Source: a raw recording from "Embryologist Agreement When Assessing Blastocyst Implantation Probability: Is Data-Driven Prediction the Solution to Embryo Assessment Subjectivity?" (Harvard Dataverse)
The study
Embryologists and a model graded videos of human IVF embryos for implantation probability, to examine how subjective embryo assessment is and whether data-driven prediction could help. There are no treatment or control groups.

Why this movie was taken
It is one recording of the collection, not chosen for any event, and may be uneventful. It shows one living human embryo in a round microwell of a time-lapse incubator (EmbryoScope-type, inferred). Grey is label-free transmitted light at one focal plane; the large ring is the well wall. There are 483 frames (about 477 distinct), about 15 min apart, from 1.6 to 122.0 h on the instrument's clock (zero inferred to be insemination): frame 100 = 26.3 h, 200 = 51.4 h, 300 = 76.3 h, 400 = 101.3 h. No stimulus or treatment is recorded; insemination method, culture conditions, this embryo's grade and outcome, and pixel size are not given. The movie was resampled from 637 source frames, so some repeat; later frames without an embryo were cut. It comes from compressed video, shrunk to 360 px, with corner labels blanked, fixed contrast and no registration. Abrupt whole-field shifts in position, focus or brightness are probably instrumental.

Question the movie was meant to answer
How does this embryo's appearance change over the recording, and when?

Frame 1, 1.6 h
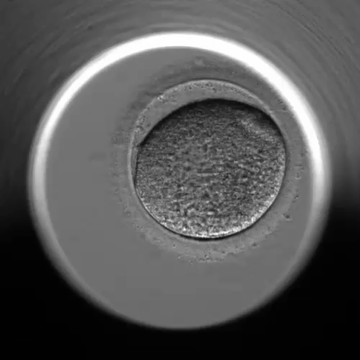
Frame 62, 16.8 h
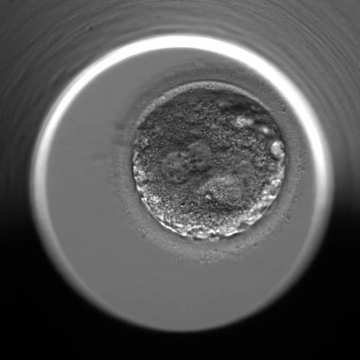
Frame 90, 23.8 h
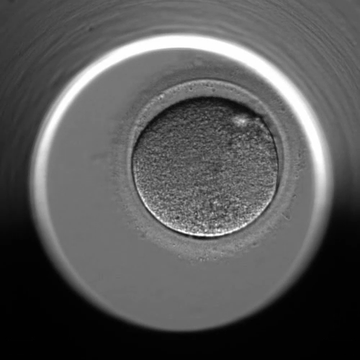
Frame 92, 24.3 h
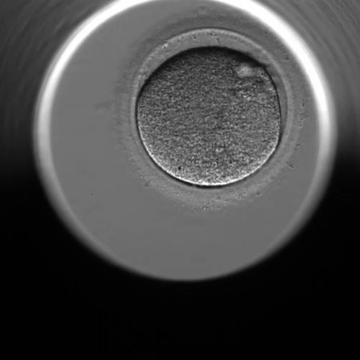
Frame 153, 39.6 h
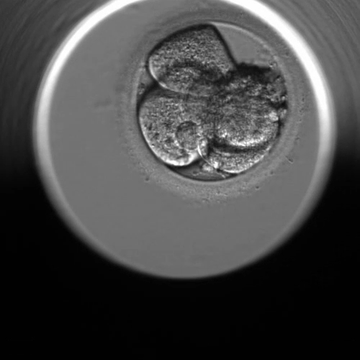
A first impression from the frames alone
The zygote fills its perivitelline space with a scalloped surface, then reverses just before pronuclear breakdown. The frames show a smooth zygote with a clear crescent at 8.3 h. It is scalloped and fills the zona at 11.8 h, remains so at 22.1 h, and is smooth and retracted by 23.8 h. The notes place smoothing at 22.3 h, one frame before pronuclear loss. Low cortical tension in interphase followed by mitotic rounding is a plausible inference. But the near-complete loss of the crescent for about 13 h also raises the possibility of reversible swelling or a broad spread of membrane folds. Onset near pronuclear appearance and reversal near breakdown suggest the surface follows nuclear state.

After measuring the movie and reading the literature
Human egg crinkles, then smooths before first division
For about 13 hours, while its two parental nuclei were visible, one fertilized human egg out of four examined had a crinkled surface pressed out against its shell, and it became smooth and rounder again within about half an hour as the nuclei disappeared.

Cause and three-dimensional form could not be tested here: the movie has no marker, one focal plane, and only 1 of the 4 zygotes examined behaved this way.

What is seen is clear. Until about frame 28 this zygote was smooth, with a crescent of space above it. From frames 29-31, around the time the pronuclei became discernible (frames 28-33), shallow dents appeared along the rim and the crescent began to close. By frame 45 the cell nearly filled the zona, with a scalloped edge that lasted until frame 83. At 84 the scallops were flattening with both pronuclei still visible; at 85 the pronuclei were gone and the surface almost smooth.

Rim roughness rose from 10.4 to 28.0 and fell from 29.0 to 12.6 in two frames. Cytoplasm texture rose too, but the rim still exceeded it, the ratio going 1.29, 1.98, 1.34. Pronuclear-region texture fell from 9.3 to 6.4 between frames 84 and 85, supporting the visual timing. Scallop positions persisted for hours, loosely (correlation 0.46 between frames 40 and 80), and were lost at 84-85. Drift was negligible; a one-frame dip in zona correlation at 84 (0.85) leaves slight refocus possible, but not for a 13-hour change.

In the three other zygotes, lower-rim roughness stayed at 9.3-9.9, and their roughest quadrants at 9-15 against 28. They lost their pronuclei without scallops to lose. So nuclear state does not by itself set this surface. In this zygote the end coincides closely with pronuclear loss; the start is gradual and could be coincidence.

A slack interphase surface drawn taut at mitotic entry is the likeliest account. Mouse zygotes double their cortical tension at mitosis onset and round up even when grossly deformed, and a mouse zygote surface distorted and then smoothed over around breakdown. Here that is analogy. Static clear blebs are a serious rival, since the lens interior is grainier than the crescent fluid. Swelling is weakly supported: area was 15% above frames 10-25 but only about 8% above frames 1-6, and the flattened cell could have redistributed.

The record does not mention this, and the source paper was not available. The nearest paper, Graham et al. 2021, describes distortion and smoothing in mouse and similar shape changes in some human embryos from abnormal zygotes. What remains new is the long-lasting scalloped form in one human zygote that went on to a blastocyst after an irregular first cleavage. Screening the rest of the deposit would give its frequency and test its timing.

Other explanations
1. Static clear blebs or bodies under the membrane, also cell-cycle-linked: about 25%. For: lens-shaped profiles with an inner arc and grainy interior, though that region includes the lens edges. The double contour at frames 31 and 84 fits dents and blebs equally. Fast cycling blebs are disfavoured by persistent positions, at 15 min sampling.

2. Reversible volume swelling, alone or with folds: about 10%. For: area +15% from frames 10-25. Against: only +8% from frames 1-6, swelling alone should not crinkle the surface, and the cell was visibly flattened beforehand, so redistribution can account for it. Not tested in 3D.

3. Separate overlying bodies: about 5%. They appear and vanish along the visible lower rim together with the outline change. One bright body at the right edge is present earlier and may be a polar body.

4. Focus or optical change: about 5%. Against: zona pattern correlation between consecutive frames is 0.97-0.99 except 0.85 at frames 83-84. That dip coincides with the smoothing; the patch lies just outside the rim, so either the moving cell edge or a slight focus change could give it. Zona returns to 0.98 next frame and pronuclei remain visible at 84.

5. Degeneration is unlikely as a full account: the embryo divided from about frame 97 and later formed an expanded blastocyst (overview sheets), though first cleavage was irregular and fragmented.

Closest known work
Nearest: PMC8713988 (Graham et al. 2021, opened, passages read). Same: zygote surface distorts and smooths over around pronuclear envelope breakdown, altering the space under the zona, with a quick area fall after breakdown; similar shape sequences in a small sample of human embryos from zygotes with abnormal pronuclear number. Differs: mostly mouse, broad outline changes with 7-9% area change; no many-scalloped rim lasting the whole pronuclear stage in the passages read. Its human supplement was not available.

PMC4725770 (Chaigne et al. 2016, opened). Same: mitotic rounding with two-fold tension rise and cortical myosin-II. Differs: mouse; the gross deformation was experimental (Myosin-Vb tail).

PMC5691257 (opened): nothing on surface folds in the passages searched.
PMC8982894 (not opened; abstract): cortical softening and contraction waves in mouse embryos, mostly after the second cleavage.
PMC11989818 (not opened; abstract): ruffling of the second polar body, not of the zygote.

Left as new: only the long-lasting many-scalloped form in one human zygote.

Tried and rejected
Whole-field shift (drift at most about 0.3 px) and repeated frames (only frame 91) do not explain it. The data are single unaveraged frames, so averaging did not produce it; it is one focal plane, so depth is unknown, and compression or contrast would not act on the rim for 13 h only. General texture increase: present, but removed by the rim/core ratio. Lighting direction: checked with the roughest quadrant. Swelling from area alone: rejected as unsupported. Lens-interior texture: inconclusive. Later blastomere scalloping could not be judged for overlap and fragments. No further movies were listed, so frequency could not be extended beyond 4.

